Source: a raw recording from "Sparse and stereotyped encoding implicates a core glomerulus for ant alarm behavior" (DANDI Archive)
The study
The authors image odour-evoked calcium signals in the antennal lobe, the brain's first smell centre, of living clonal raider ants (Ooceraea biroi). They ask how alarm pheromones are represented across glomeruli and how alike this is between individuals. Other recordings use general odorants or paraffin oil (control).

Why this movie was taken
It is one of many recordings, from the unilateral alarm pheromone set, not chosen for what it shows. A worker aged 97-104 days expresses GCaMP6s in olfactory sensory neurons (ObirOrco-QF2, 15xQUAS-GCaMP6s; also carries ie1-DsRed); glomeruli brighten as calcium rises. The alarm pheromone 4-methyl-3-hexanol (48%) is given from 2.3 to 7.3 s. Right antennal lobe; up is lateral, right is anterior (possibly rotated or mirrored). Left: fluorescence, dim planes brightened. Right: largest dF/F among planes against the first two volumes, black (0% or less) to white (+259%); falls are not shown, and movement or depth drift can cause speckle, patches or bright edges. Maximum projection of 8 of 33 planes (35-140 µm deep), so depth is lost. 40 volumes, about 1.2 s apart, 0-47.18 s; 0.385 µm per pixel. Sideways shifts corrected per plane; bleaching not corrected.

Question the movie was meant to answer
Does fluorescence in the antennal lobe change around the odour stimulus, and if so where, when and for how long?

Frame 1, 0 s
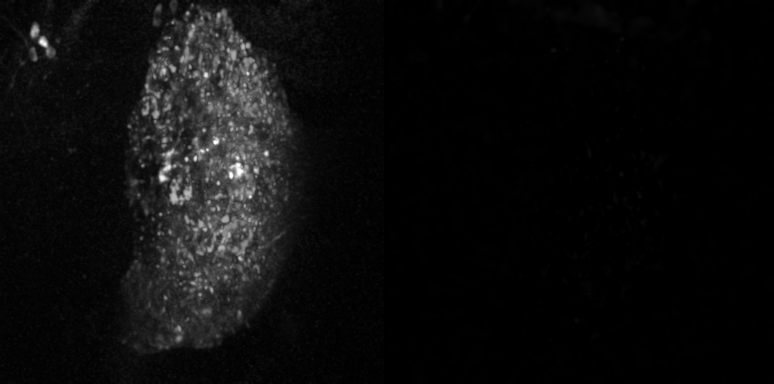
The antennal lobe is at rest, its sensory axons holding baseline calcium before the pheromone arrives. Olfactory sensory neurons in the antenna send axons through the antennal nerve into this lobe, where axons sharing a receptor generally converge on one glomerulus and synapse onto projection neurons and local interneurons. Clonal raider ants have roughly 500 glomeruli, reflecting their expanded odorant receptor family. Orco is the co-receptor these receptors need to form odour-gated cation channels; binding depolarises the neuron, spikes reach the axon terminals, and calcium enters through voltage-gated channels. Because the Orco driver puts GCaMP6s in the sensory neurons, the signal reports this input rather than the output of the lobe.

The resting fluorescence fills an elongated lobe with densely packed small profiles, probably glomeruli and axon bundles overlapping in depth. Brighter spots may hold more sensor or more resting calcium, so they do not by themselves mark activity. A few bright, cell-like bodies lie outside the lobe, and their identity is uncertain. The dF/F map is almost empty, as expected for a volume that helps define its own baseline. Next, 4-methyl-3-hexanol will test whether an alarm pheromone recruits a few glomeruli or many.

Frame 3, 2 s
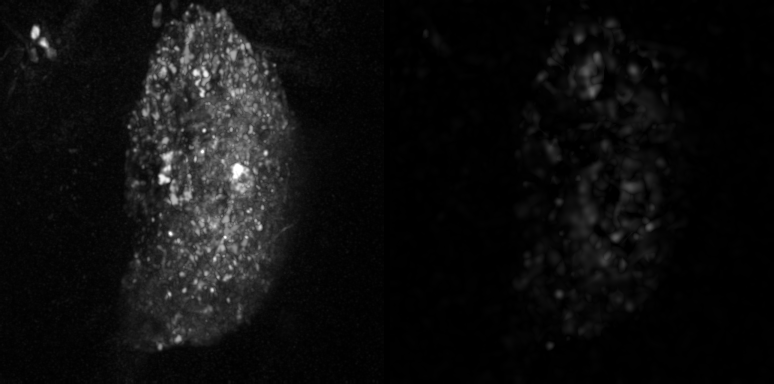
The antennal lobe changes just as the pheromone is due to arrive, but tissue movement probably explains much of the change, so a sensory response is not yet clear. The dF/F map shows weak, scattered rises along almost the whole lobe, while in the fluorescence some bright central profiles fade or disappear and others appear. Simultaneous gains and losses across neighbouring profiles suggest that the tissue shifted in depth, perhaps from muscle or haemolymph movement, bringing different glomeruli and axon bundles into the imaged planes. A faint arc had already appeared at 1 s, before the odour, so not all of this signal is evoked.

A cluster near the lateral end brightens in both fluorescence and dF/F, but a narrow band beside the brightest resting profile rises about as much, so neither can be called early calcium entry. If sensory neurons carrying receptors for 4-methyl-3-hexanol are starting to fire, their rise should strengthen and stay in place while the odour continues; a shift in depth could instead persist without following the odour.

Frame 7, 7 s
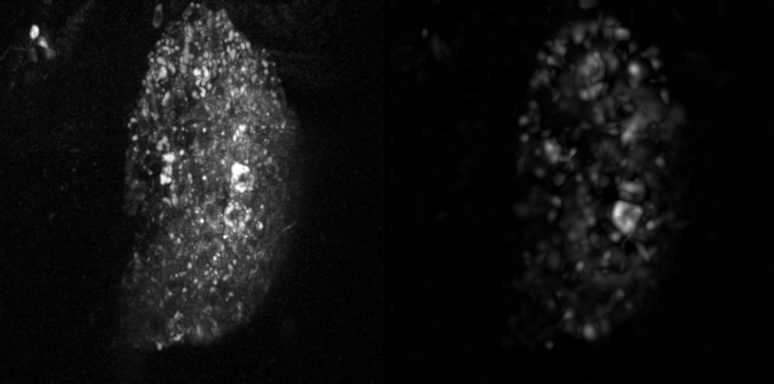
One glomerulus-sized region now stands out as the best candidate for pheromone-driven calcium entry, about 4 s into the odour. It lies in the anterior half of the lobe, just medial to the brightest resting profile. It shows as a crescent at 6 s and a filled, polygonal patch at 7 s, while a ring of bright profiles emerges there in the fluorescence. If real, sensory axons sharing a receptor for 4-methyl-3-hexanol are probably firing into it, and GCaMP6s is integrating their calcium; the delay may include odour delivery.

Two further places begin to brighten at 7 s, as the odour ends: a streak lateral to the brightest resting profile and a spot at the medial end of the lobe. Either could be the start of input to other glomeruli, but the weaker scattered pattern strengthens at the same time. That pattern, including the lateral cluster, probably reflects movement, because it nearly vanishes at 5 s and then returns in the same places. A fall in the focal patch after odour offset, independent of its neighbours, would support a sensory response.

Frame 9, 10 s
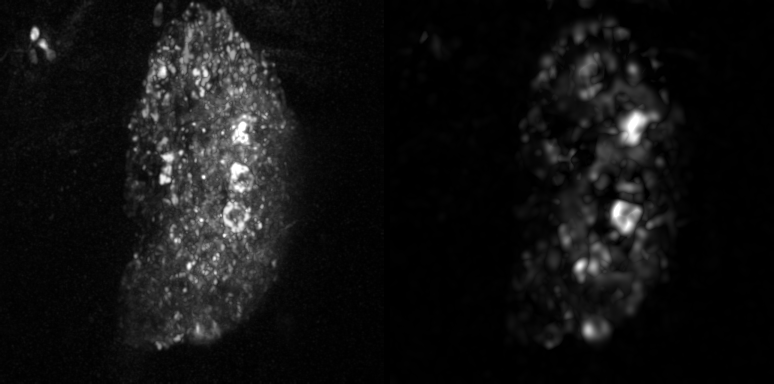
The pheromone response spreads from one glomerulus to a small, spatially separated set. A second glomerulus-sized region in the anterior half, lateral to the brightest resting profile, was only a faint streak at 7 s; it brightens sharply by 8 s and further by 10 s in both fluorescence and dF/F. By 10 s a cluster of profiles in the medial half and a rounded patch at the medial end of the lobe also brighten strongly, to more than 100%, so they are probably further glomeruli with responsive axons. The first patch strengthens in place, while the bright resting profile barely changes. Growth confined to a few sites fits calcium entry better than a depth shift of the whole lobe, and the same four places brightened in another trial of this pheromone in this ant. In clonal raider ants, other alarm pheromones also activate only a few of the roughly 500 glomeruli [PMC11265976].

In fluorescence, the first site is now a clear ring. In honeybees, axons from one sensillum type end mainly in the outer region of glomeruli [PMC4148592], which could explain this.

All four sites outlast the nominal odour offset at 7.3 s, probably because of delivery delay, lingering odour, continued firing or slow GCaMP6s decay.

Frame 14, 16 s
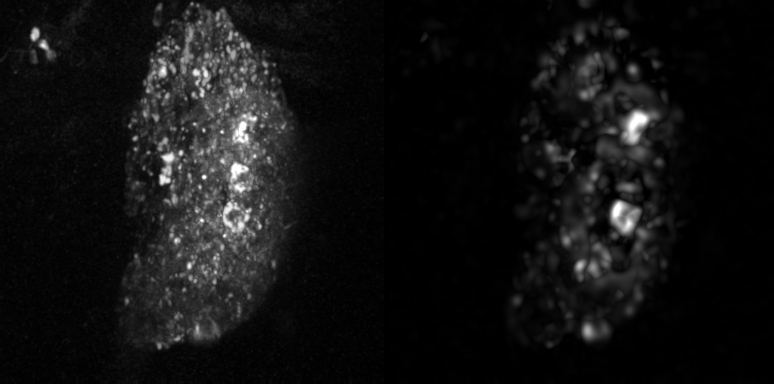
Calcium in the responding glomeruli reaches its peak and starts to ease, while the set of active sites stays the same from 10 to 16 s. The medial glomerulus is strongest at about 11–13 s and then falls by roughly a tenth. The medial-end patch and the medial-half cluster fall by about a fifth or more, although the scattered pattern around them stays similarly strong. The lateral glomerulus looks constant, but it exceeds the display limit over this period, so its true course near the peak is hidden.

This is almost 9 s after nominal odour offset. GCaMP6s signals usually fall within a few seconds once firing stops, so slow sensor decay alone is unlikely to hold calcium this high. The sensory axons are probably still being driven, though perhaps less strongly, by pheromone lingering in the airflow or in the antennal sensilla, or by firing that outlasts the odour. In moths, apparently sustained pheromone responses have been traced partly to odour sticking to delivery tubing [PMC11449909].

The falls are still small, so a contribution from movement cannot be excluded.

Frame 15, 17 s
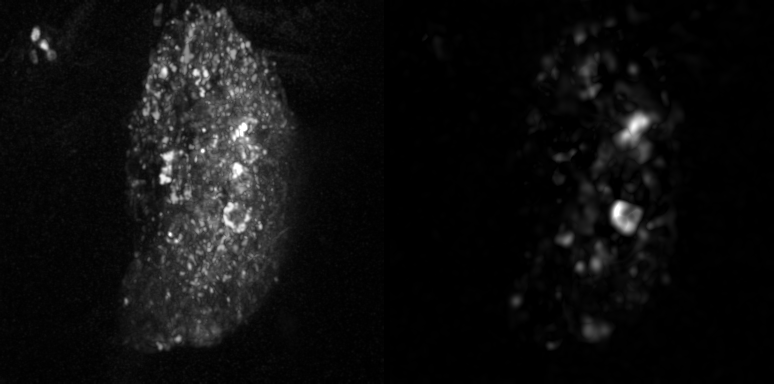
The two anterior responding glomeruli keep elevated calcium while much of the weak pattern around them collapses within about one volume, which separates sensory input from tissue movement better than any earlier moment. Between 16 and 17 s the scattered rises dim across most of the lobe, and the bright resting profile between the two sites shrinks from a cluster to a compact spot. So many profiles changing at once fits the lobe shifting back toward its baseline depth, much as at 5 s, rather than many axon populations falling silent together.

The medial glomerulus keeps most of its strength and its ringed polygonal outline through this shift, so its sensory axons are probably still loaded with calcium. The lateral one stays bright but changes outline, extending medially, so its apparent shape depends partly on depth. The medial-half cluster and the medial-end patch lose about half their signal, so their size depends more on depth, yet they remain well above the collapsed scatter and above their level at 5 s. This weakens the worry that a lasting shift produced these sites. Both anterior glomeruli are now below their peak, but this step cannot separate calcium loss from the shift.

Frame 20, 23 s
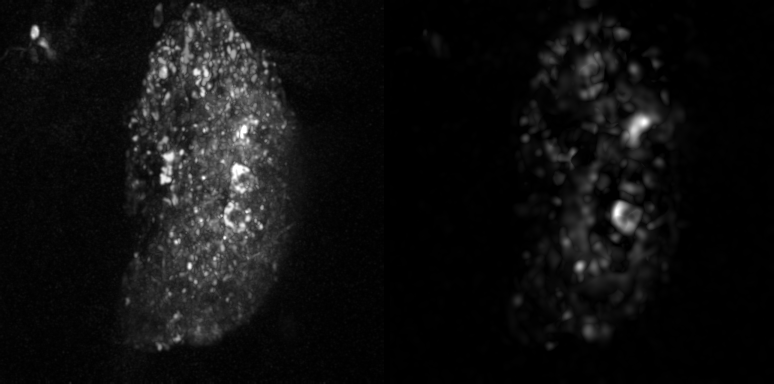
Calcium in the responding glomeruli is now declining slowly, about 16 s after nominal odour offset, though it is still well raised. The lobe meanwhile appears to move in and out of its baseline depth: the scattered rises return at 18 s, fade through 22 s and return at 23 s. Comparing moments with similar tissue position, 17 with 22 s and 18 with 23 s, both anterior glomeruli lose about 10–20% each time. At 23 s, in a position like that at 13 s, the medial-end patch has lost more than half of its rise. Axon firing is therefore probably weakening as the pheromone clears or the receptors adapt, with calcium being pumped out only a little faster than it enters.

The lateral site's outline alternates with the movement, supporting depth as the cause of its changing shape. A ring beside the bright resting profile also comes and goes with the scattered pattern, so it is probably a glomerulus shifting into view rather than another responder. The recurring movement could come from muscle or haemolymph pumping.

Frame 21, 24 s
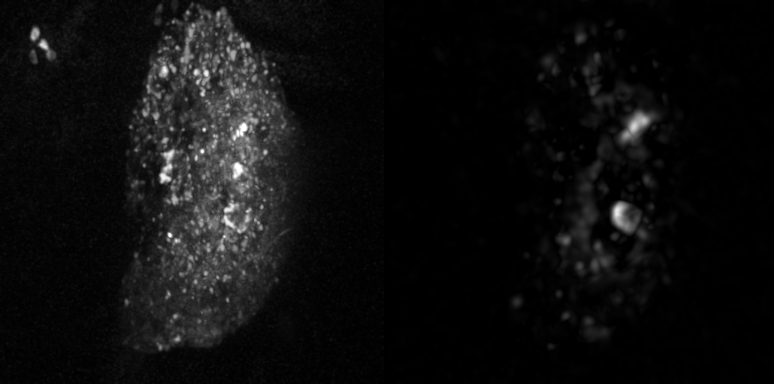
The two anterior responding glomeruli keep their calcium raised while the lobe swings back toward its baseline depth, repeating the separation seen at 17 s. Within one volume the scattered rises fade across most of the lobe and the ring beside the bright resting profile disappears again. The cell-like bodies outside the lobe change appearance at the same moment, which fits movement of the whole tissue better than silencing of many axon populations.

The medial glomerulus holds its outline, so its sensory axons probably remain loaded with calcium about 17 s after nominal odour offset. The lateral one again extends medially, as it did at 17 s. Compared with that moment, when the tissue lay in nearly the same position, both have lost about a fifth to a quarter of their rise, which supports slow calcium clearance.

With the scatter gone, a faint, diffuse band remains posterior to the medial glomerulus. It lies where the arc appeared at 1 s, before the odour, so it is more likely displaced or out-of-focus tissue than weak pheromone input.

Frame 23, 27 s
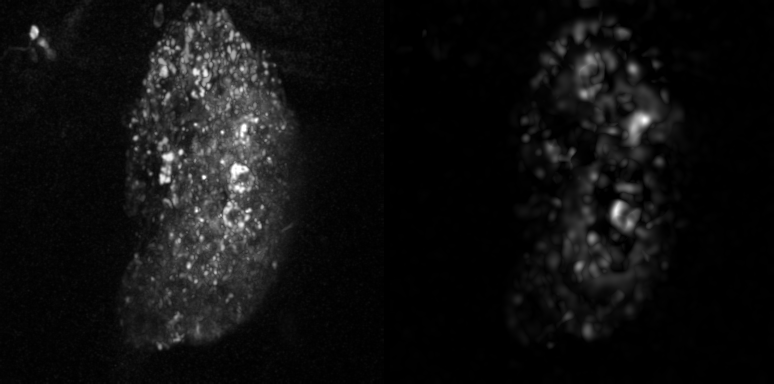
The antennal lobe is moving away from its baseline depth again, while the two anterior responding glomeruli keep raised calcium almost 20 s after nominal odour offset. The scattered rises return partly at 25 s and more strongly by 27 s, the ring beside the bright resting profile reappears with them, and the cell-like bodies outside the lobe change too. Such a joint change fits tissue displacement better than new sensory input. The lateral cluster, now a set of nested curved edges, is probably part of this, although weak input there cannot be excluded.

The medial glomerulus stays in place but loses its even filling: its posterior wall remains bright while a dark notch opens anteriorly. Part of this comes with the depth change, since the interior dims within a volume or two. Yet at 13 s, with the tissue in a similar position, the interior was still well filled and the whole glomerulus nearly twice as bright, so calcium clearance probably contributes. The lateral glomerulus again draws in its medial extension while its core stays bright, so weaker but continuing axonal drive remains the likelier reading.

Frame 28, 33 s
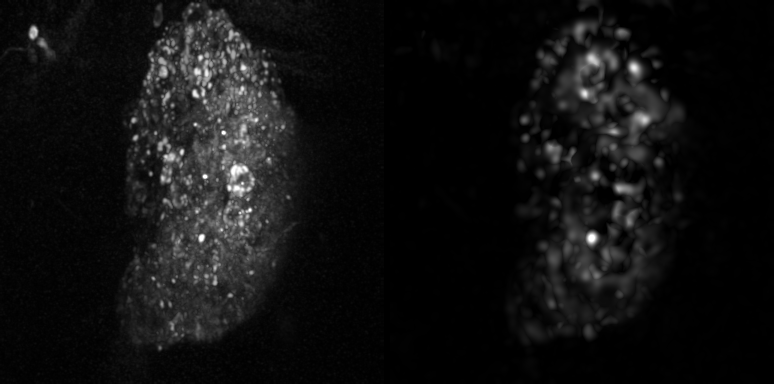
The two anterior responding glomeruli continue to lose calcium, about 22–25 s after nominal odour offset. Both dim stepwise from 29 to 33 s in fluorescence and dF/F, while the scattered rises and the ring beside the bright resting profile remain strong. Such a selective fall suggests that the sensory axons fire less as pheromone clears or receptors adapt, so calcium extrusion outpaces entry. It extends the slow decline already seen at matched tissue positions since about 13 s. The medial glomerulus falls further, its bright posterior wall fading to weak fragments, and the medial-end patch has faded close to the surrounding scatter. Because the lobe also stays away from its baseline depth, further drift could exaggerate the loss; bleaching alone should not single out these sites.

A compact spot posteromedial to the medial glomerulus brightens abruptly at 29 s and stays bright. It was already faintly present at 27 s and dimmed at 28 s along with the scatter, so it is more likely a small axonal structure shifting into view than a late odour response, although local calcium entry remains possible.

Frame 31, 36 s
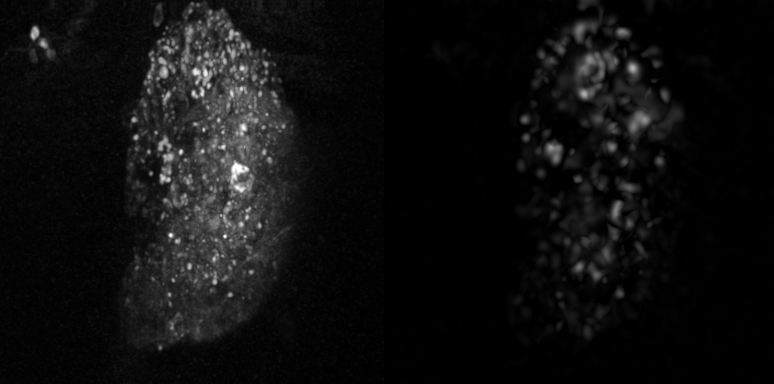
A partial return of the lobe toward its baseline depth supports real calcium loss in the medial glomerulus. Little changes in the surroundings through 35 s, while both anterior glomeruli dim a little further. Then, within one volume, the scattered rises weaken by more than a third, the compact posteromedial spot nearly disappears, the bright resting profile changes outline and the cell-like bodies outside the lobe change too. Such a joint switch fits tissue movement, and it makes the compact spot a structure passing through the imaged depth rather than a late odour response.

The return stops short of the position at 17 and 24 s, so 28 s, when the scatter was about as strong, is the fairer comparison. The medial glomerulus then still showed a notched patch; now only a fragment of its posterior wall brightens slightly, and its mean rise is less than half as large. Its sensory axons have probably lost most of their drive by about 29 s after nominal odour offset. The lateral glomerulus's core brightens slightly with the return and keeps about two thirds of its strength at 28 s, suggesting remaining input or slower clearance.

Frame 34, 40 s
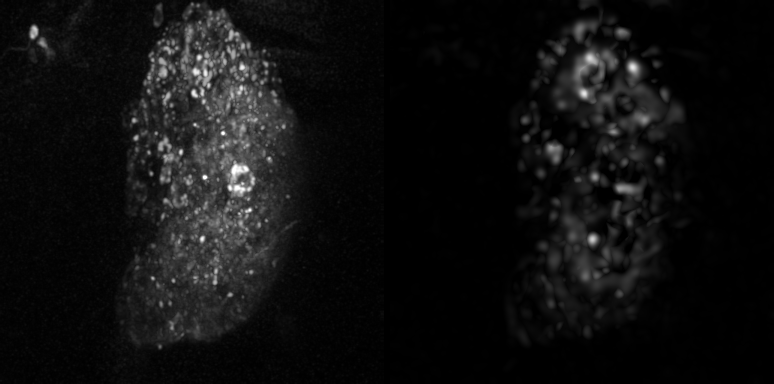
The antennal lobe shifts away from its baseline depth once more, and the two anterior pheromone-responsive glomeruli do not recover with it, so most of their evoked calcium has probably been cleared by about 33 s after nominal odour offset. The shift comes within one volume, between 36 and 38 s. The compact posteromedial spot returns, the bright resting profile opens into a ring with a stronger medial edge, and the cell-like bodies outside the lobe change too. The pattern then largely holds to 40 s.

The medial glomerulus shows only a fading fragment of its posterior wall. Its filled patch is now absent on both sides of the swing, which strengthens the case for calcium clearance over depth loss. The lateral glomerulus's core keeps dimming from 38 to 40 s while its neighbours stay steady, fitting a slower decline in axonal calcium; what remains shows that its input need not have ended.

Smooth, weak rises spread through the medial half and around the lateral glomerulus. Because they strengthen with the shift, and a haze lay around the lateral site as early as 5 s, before that glomerulus responded, they are probably displaced or out-of-focus tissue, though broad weak input cannot be excluded.

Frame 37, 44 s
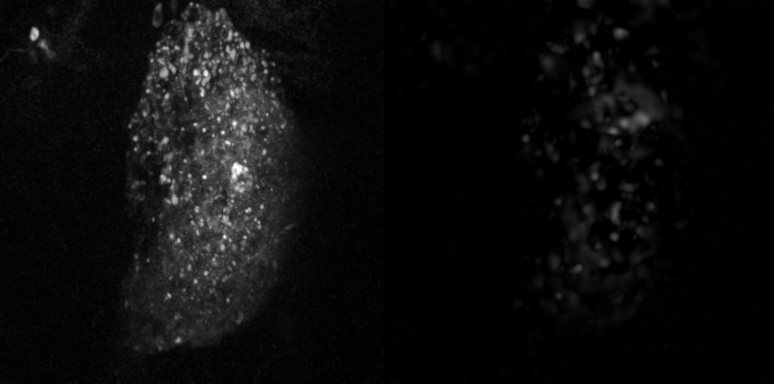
The antennal lobe returns toward its baseline depth and leaves a sparse map, which suggests that much of the pheromone-driven calcium has been cleared about 36 s after nominal odour offset. Little changes through 42 s. Then, within one volume, the nested lateral edges and scattered rises collapse, the compact posteromedial spot all but vanishes, the bright resting profile closes from a ring into a cluster and the cell-like bodies outside the lobe change. So broad a switch fits tissue movement, not many axons falling silent together.

The emptiness should not be read as complete rest: fluorescence across the non-responding lobe has fallen by nearly a fifth since the start, probably mainly from bleaching, so small remaining rises are hidden. In the medial glomerulus only the posterior wall fragment brightens slightly; the filled patch seen at 17 and 24 s stays absent, a loss too large for that fading to explain. The lateral glomerulus keeps a weak core that again extends medially, so its residual calcium probably clears more slowly. The smooth rise around it partly survives the return; because a similar haze was there at 5 s, displacement is likelier than neighbouring input.

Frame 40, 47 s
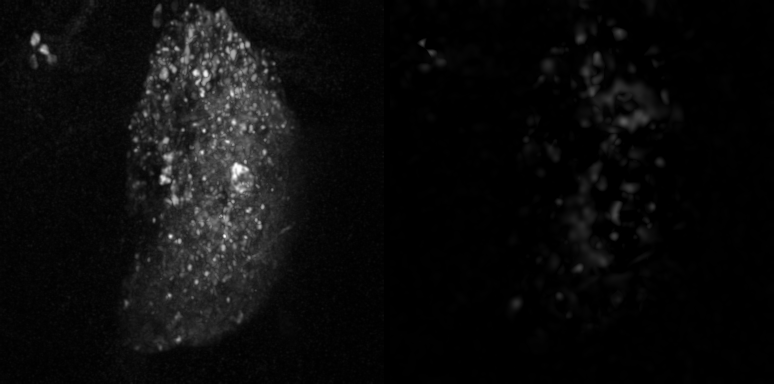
The antennal lobe ends the recording with little evoked calcium visible, about 40 s after nominal odour offset, and no sign that the responding glomeruli are being driven again. The lateral glomerulus's core dims slightly further, fitting continued clearance of its axonal calcium. In the medial glomerulus only the weak posterior wall fragment persists, which may be residual calcium or a small remaining displacement. Fluorescence across the lobe has faded by nearly a fifth since the start, so weak remaining calcium could be missed.

The lobe stays near its baseline depth but is not still. A patch at its posterior margin brightens through 46 s and fades by 47 s, while the diffuse band behind the medial glomerulus weakens and partly returns. The cell-like bodies outside the lobe also change, so brief tissue movement is likelier than a new response. The smooth rise around the lateral glomerulus persists, probably as displaced tissue.

Across the movie, this pheromone probably drove a small, separated set of sites: two anterior glomeruli, a medial-half cluster and a medial-end patch. Their calcium rose within seconds, peaked after nominal offset and then declined slowly. Movement limits confidence in weaker responses, and projection neuron firing cannot be judged from this sensor.

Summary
Olfactory sensory axons carry antennal odour signals into glomeruli, and GCaMP6s reports calcium in those axons. At 0 s the lobe is at rest. During 4-methyl-3-hexanol (2.3–7.3 s), scattered rises appear from about 2 s, but they come and go with changes across the whole tissue, so movement probably causes most of them. A few places behave differently. A medial glomerulus in the anterior half fills at 6–7 s and a lateral one brightens at 7–10 s. A cluster in the medial half and a rounded patch at the medial end join by 10 s. This suggests firing in a few receptor-defined axon populations. All peak at about 10–13 s, after nominal offset, and then decline slowly. At matched tissue positions both anterior glomeruli have lost about a third by 23 s and are near half of their visible peak by 27–29 s. By 36 s the medial patch is reduced to fragments, while the lateral one keeps a weak core that fades further by 47 s. The sensory input was therefore probably sparse and outlasted the nominal odour. The sensor cannot show whether projection neurons followed it.

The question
Largely answered. Fluorescence changes around the stimulus, most convincingly in two separated anterior-half glomeruli on either side of a bright resting profile, and also in the medial-half cluster and the medial-end patch, whose strength depends more on depth. Against 0 s, all four are strong at 10 s. At 24 s the two anterior glomeruli are still bright, and by 44–47 s little remains. They appear at about 6–10 s, peak by 13 s and fall gradually, without a plateau ending at one moment. Their persistence through the swings at 17 and 24 s, and the anterior glomeruli's steady loss at matched positions, favour calcium over movement. A second trial of this pheromone in the same ant lights the same four places with similar timing, whereas a trial with 6-methyl-5-hepten-2-one leaves them almost dark and activates other sites, so the pattern is probably odour-specific. No paraffin-oil control was compared. Depth shifts, signal clipped at the peak and fading of the whole lobe by nearly a fifth leave exact sizes and end times uncertain.

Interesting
1. Calcium stays high long after nominal offset, with a fall to half taking about 15 s from the peak. Lingering pheromone or persistent firing could maintain it; slow sensor decay alone is unlikely. In moths, sustained responses have been traced partly to odour sticking to tubing, though some late activity remained without it [PMC11449909]. I am confident of the persistence, not its cause. Measuring odour with a photoionisation detector, recording from sensilla, and lowering the concentration would test this.

2. The medial glomerulus responds about one volume earlier than the lateral one, and it also leads in the same ant's second trial. Their axons may differ in receptor sensitivity or in how the odour reaches them. Confidence is moderate for the order and low for the cause. The medial one's deeper final fade was not repeated in that trial, so depth may explain it. Faster imaging, three-dimensional registration and a dose series would help.

3. The medial glomerulus appears ringed at 10 s, with a brighter edge than core. Sensory axons may terminate mainly in its rind, as those from one sensillum type do in honeybees [PMC4148592], although projecting different depths together could contribute. Confidence is moderate for the ring, low for the anatomy. High-resolution stacks of labelled sensory axons with a synaptic counterstain would test it.

